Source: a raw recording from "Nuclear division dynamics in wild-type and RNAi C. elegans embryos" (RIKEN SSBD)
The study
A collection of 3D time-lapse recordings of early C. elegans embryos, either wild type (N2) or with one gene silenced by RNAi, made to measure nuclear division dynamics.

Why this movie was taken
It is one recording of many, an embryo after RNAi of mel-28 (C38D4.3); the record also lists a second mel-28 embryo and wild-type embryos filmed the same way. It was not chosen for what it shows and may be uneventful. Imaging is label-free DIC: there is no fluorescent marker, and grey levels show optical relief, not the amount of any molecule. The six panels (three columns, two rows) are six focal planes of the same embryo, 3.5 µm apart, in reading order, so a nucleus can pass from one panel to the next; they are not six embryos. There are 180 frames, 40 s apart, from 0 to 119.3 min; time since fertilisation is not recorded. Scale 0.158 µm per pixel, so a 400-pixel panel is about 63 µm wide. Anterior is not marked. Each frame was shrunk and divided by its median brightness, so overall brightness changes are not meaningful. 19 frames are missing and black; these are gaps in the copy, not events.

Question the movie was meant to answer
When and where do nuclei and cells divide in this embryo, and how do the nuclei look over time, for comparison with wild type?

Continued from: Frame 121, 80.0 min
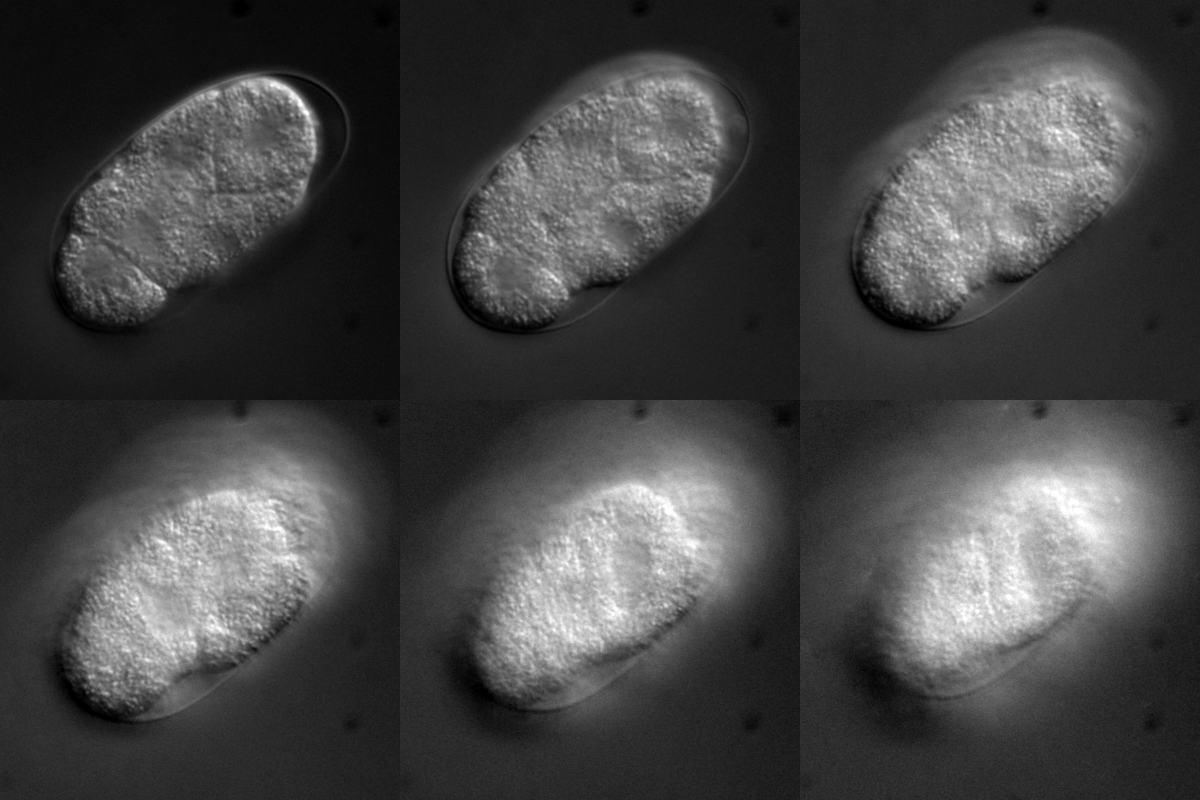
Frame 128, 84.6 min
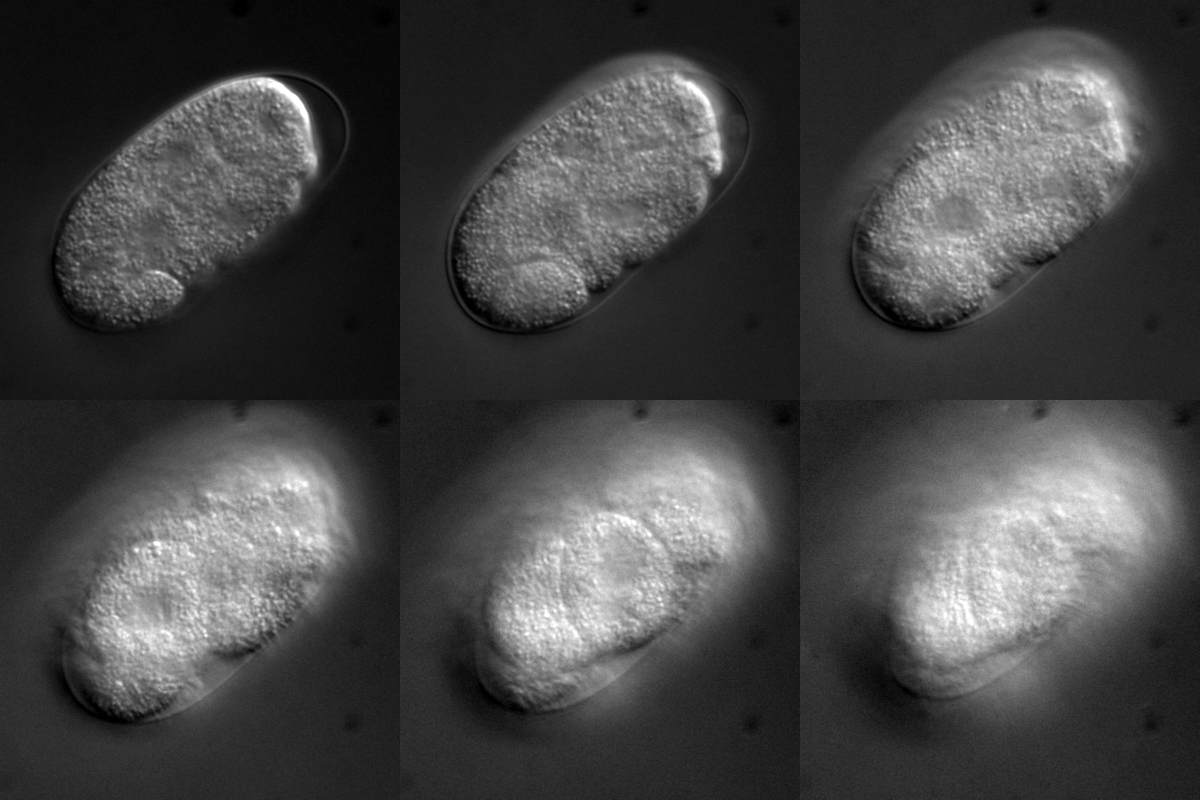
P2 has probably divided, and EMS probably finished dividing shortly before it. P2's smooth centre was still broad at 81.3 min. Between 82.0 and 83.3 min a notch cut into the posterior surface and a contact ran across P2's territory, so that by 83.3 min a rounded lobe about 12 µm across lay at one flank and a second region filled the posterior tip above it. The smooth centre filled with granules over the same minutes, as a spindle region does after anaphase. This timing, 2 to 4 min after P2's nucleus lost its outline, fits cytokinesis into C and P3. A neighbour sliding over P2 could give a similar outline, and neither new cell yet has a clear nucleus.

Just anterior to P2, a compact disc about 7 to 8 µm across persists at mid-depth. A fainter clearing lies in the uppermost plane, with granular cytoplasm in the plane between, so these are two bodies rather than one that moved. Their depth separation fits two EMS daughters, although no EMS furrow was followed and one could belong to an AB descendant.

A deep cell, probably an ABp descendant, has a compact nucleus at 81.3 min that becomes broader and paler as the cell's outline sharpens, suggesting mitotic entry. An anterior cell's disc also fades, and the anterior surface becomes notched, without a completed furrow.

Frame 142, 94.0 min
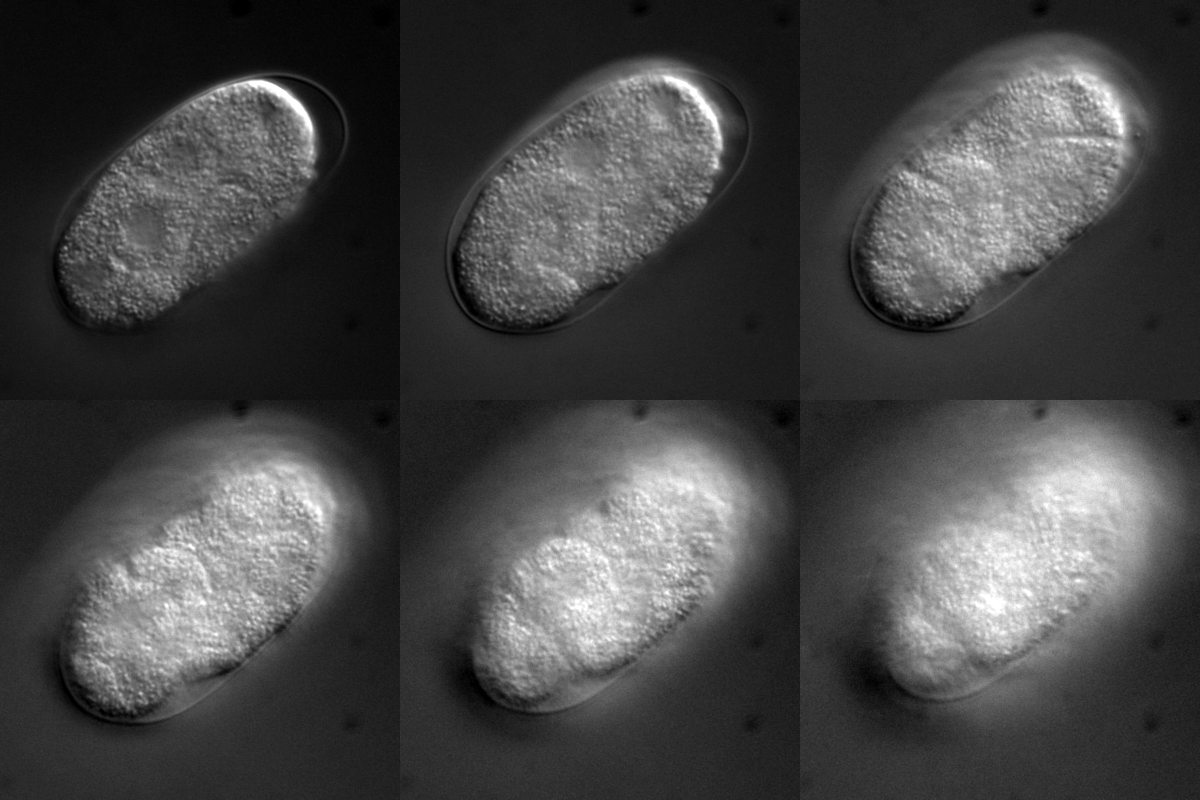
Several cells have probably completed mitosis and rebuilt nuclei. A deep cell, probably an ABp descendant, loses its sharp round outline between 86.0 and 89.3 min, and a smaller lobe appears beside it at the flank, fitting division, although sliding is possible. Anteriorly, a cell rounds up at 86.0 min and the surface then smooths. A straight contact appears there by 92.6 min and persists, probably a flattened boundary between AB descendants, while small clearings mark likely nuclei on either side.

Just anterior to P2's territory, compact discs occupy both an upper plane, sharpening from about 89 min, and one about 10 µm deeper, with granular cytoplasm between them, so they cannot be one 7 to 8 µm nucleus. They probably belong to EMS daughters separated through depth, although no furrow was followed. The upper disc persists, whereas the deeper one broadens as its cell rounds by 94.0 min and is fading, perhaps entering mitosis.

Two further clearings form at the posterior end at about 89 to 91 min, one at the tip in the uppermost plane and one in the lower lobe. Two nuclei re-forming together, about 7 min after the posterior notch appeared, support P2 having divided into C and P3. Nuclear reassembly thus continues despite depletion.

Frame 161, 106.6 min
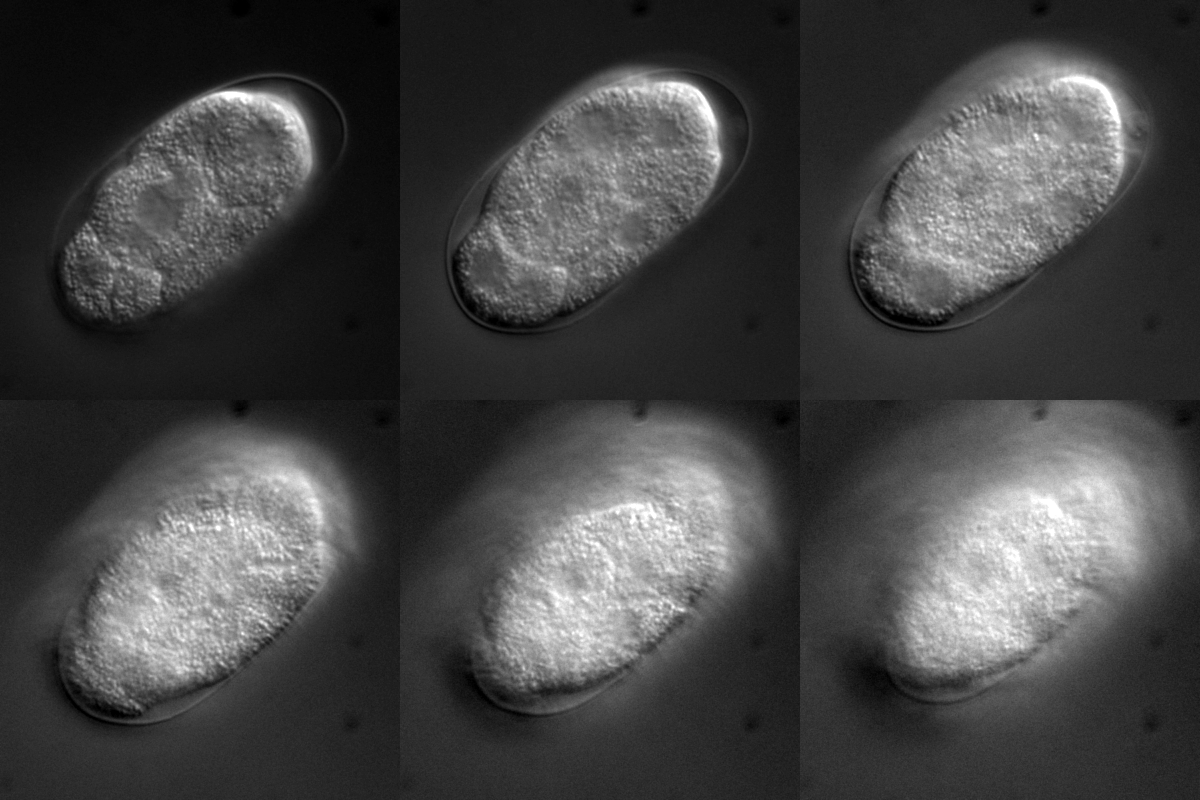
Several nuclei have matured through interphase, and at least one cell is now probably entering mitosis. By 100.0 to 102.6 min, the disc just anterior to P2's territory is about 7 µm across with a clearer rim, its sharpest boundary so far. Two anterior cells, probably AB descendants, also show distinct discs. Granule exclusion therefore still recovers after mitosis, though DIC cannot show whether pores or import have.

That nucleus, presumably in an EMS daughter, blurs by 104.6 min and becomes an irregular clearing about 10 µm across by 106.6 min, fitting envelope breakdown. The anterior discs also fade, but may simply have left focus.

At the posterior end, one nucleus lies at the tip in the uppermost plane and another in the third plane, roughly 9 to 10 µm apart in three dimensions. A contact between their two cells is visible in the uppermost plane from about 96 to 99 min and sharpens again at 105 to 107 min. C and P3 are therefore probably both present. About 84 min after first cytokinesis, the embryo appears to have far fewer cells than wild type would (roughly two dozen), supporting cumulative cell-cycle delay.

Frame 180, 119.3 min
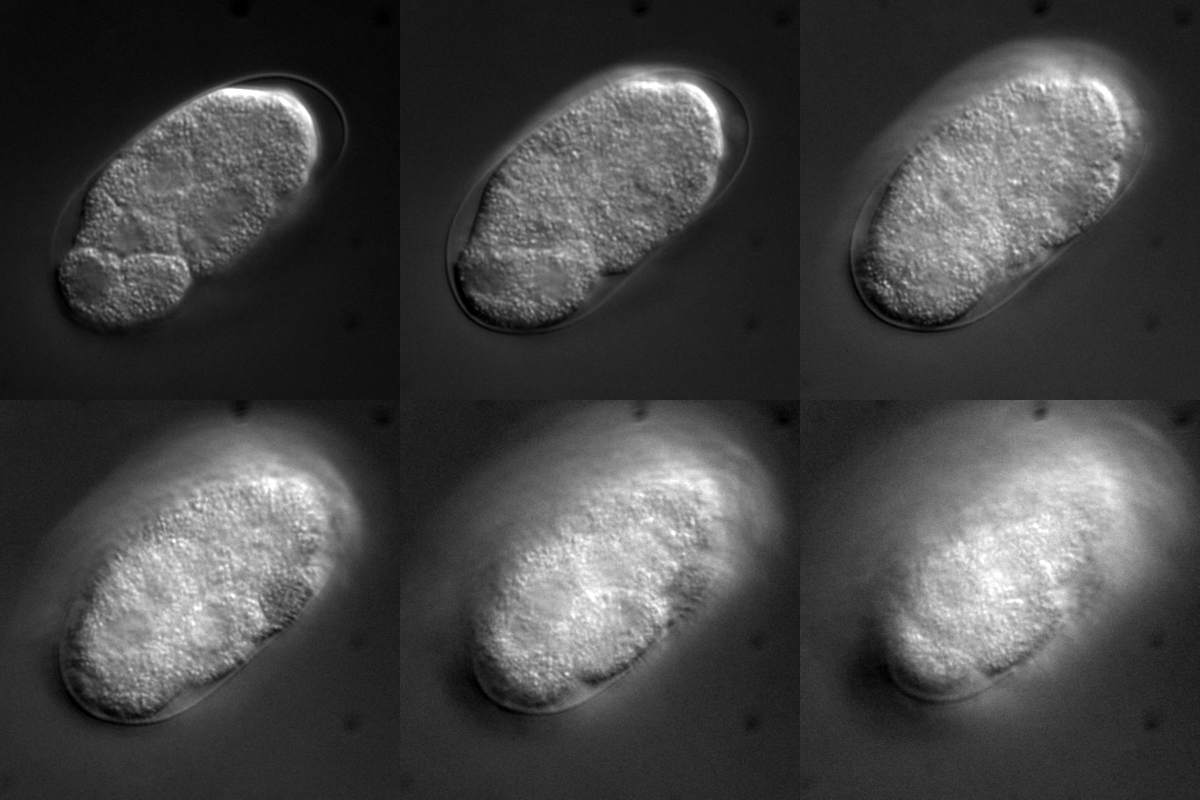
The EMS daughter just anterior to the posterior pair has probably divided. Its nucleus lost its outline by 106.6 min. A furrow beside it deepened between 110.6 and 112.0 min, leaving a rounded lobe against the two posterior cells, and a small clearing, probably a new nucleus, stands in that lobe by 113.3 min.

The posterior pair, probably C and P3, are now out of step. The deeper cell's nucleus is a compact disc about 7 µm across at 108.6 min. It becomes a broader, softer clearing by 113.3 min as the cell rounds and its anterior contact straightens, then fades by 119.3 min, fitting mitotic entry. The cell at the tip instead keeps a compact disc to the end. The notch between them in the uppermost plane at 119.3 min marks the contact that already separated them, sharpened by rounding, so it is not a new furrow. The deeper cell has not yet visibly begun cytokinesis.

AB descendants notch the anterior surface deeply at 110.6 min in several planes. The lobes flatten by 117.3 min, favouring another division, although transient cortical contraction remains possible. MEL-28-depleted cells therefore still cycle, but slowly, with soft-edged nuclei; chromosome fidelity remains untested.

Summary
The zygote polarised and divided even though its nuclei formed slowly and stayed small. Its actomyosin cortex ruffled, then gathered into a pseudocleavage furrow (peak 8.7 min) that relaxed by 11.3–12.7 min. Small pronuclei met posteriorly at about 12–12.7 min, the maternal one in a fast final run, as dynein on the sperm aster would produce. The first cytokinetic furrow was deep at 22.7 min and left a larger AB and smaller P1 by 24.7 min. P1's nucleus was a distinct disc only by about 37 min. AB furrowed at 38–39.3 min, but P1 only at about 50–52 min, giving four cells by about 54–57 min. ABa, and probably ABp, divided at 58.7–61 min. EMS and P2 nuclei, about 6–8 µm across, were clear from about 64 min and lost their outlines at 74.6 and about 80 min. P2 probably divided at 82–83.3 min, and two posterior cells with their own nuclei followed. An EMS daughter divided at about 111–112 min. Pole separation and cortical contraction thus continued while nuclear assembly was probably impaired and the cycle slow.

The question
Partly answered. The first three divisions can be timed and placed: the zygote at 21.3–24.7 min, AB at 38–39.3 min with a spindle tilted through depth, and P1 posteriorly at 50–54 min. Against two wild-type embryos filmed the same way, the first-to-AB furrow interval is about 16 min rather than 12, P1 trails AB by 11–13 min rather than about 2, and the next AB-lineage furrows come about 21 min after AB's rather than 13. Wild-type nuclei are about 8.5–9 µm across, sharply edged and plain within about 3–6 min of the first cytokinesis. Here they are about 6–8 µm, softer, and take over 10 min to stand out, and AB never showed a crisp one. Later division times and lineages are uncertain because cells overlap and few furrows can be followed to closure. Unlabelled DIC reveals neither chromosomes nor pores, so segregation fidelity and envelope integrity remain unanswered.

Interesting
1. P1 furrowed 11–13 min after AB. A second depleted embryo showed a milder lag of about 7–8 min, so the direction is repeated but the size varies. In other work P1 lags by about 2.5 min in controls, and ATL-1 depletion partly relieves a longer lag caused by removing MEL-28's AT-hook domain (PMC4920428). I am confident of the delay here, but not of its cause. Test: co-deplete ATL-1 or CHK-1 in this background and film histone and a replication marker.

2. Nuclei in P1, EMS and P2 became visible only late in interphase (about 37 and 64 min). Slow import or pore assembly could delay their growth, and residual MEL-28 may allow it at all. Confidence is moderate. Test: measure import with an NLS reporter and pores with a tagged nucleoporin, after degron depletion of MEL-28.

3. The maternal pronucleus accelerated to roughly 14 µm/min, suggesting that dynein can engage a poorly built nucleus. Confidence is moderate, as the pronucleus was faint and tracked across planes. Other MEL-28-defective embryos often fail pronuclear meeting (PMC4920428), so this depletion may be partial. Test: track tubulin and histone at faster intervals, with and without MEL-28, and check dynein at the envelope.

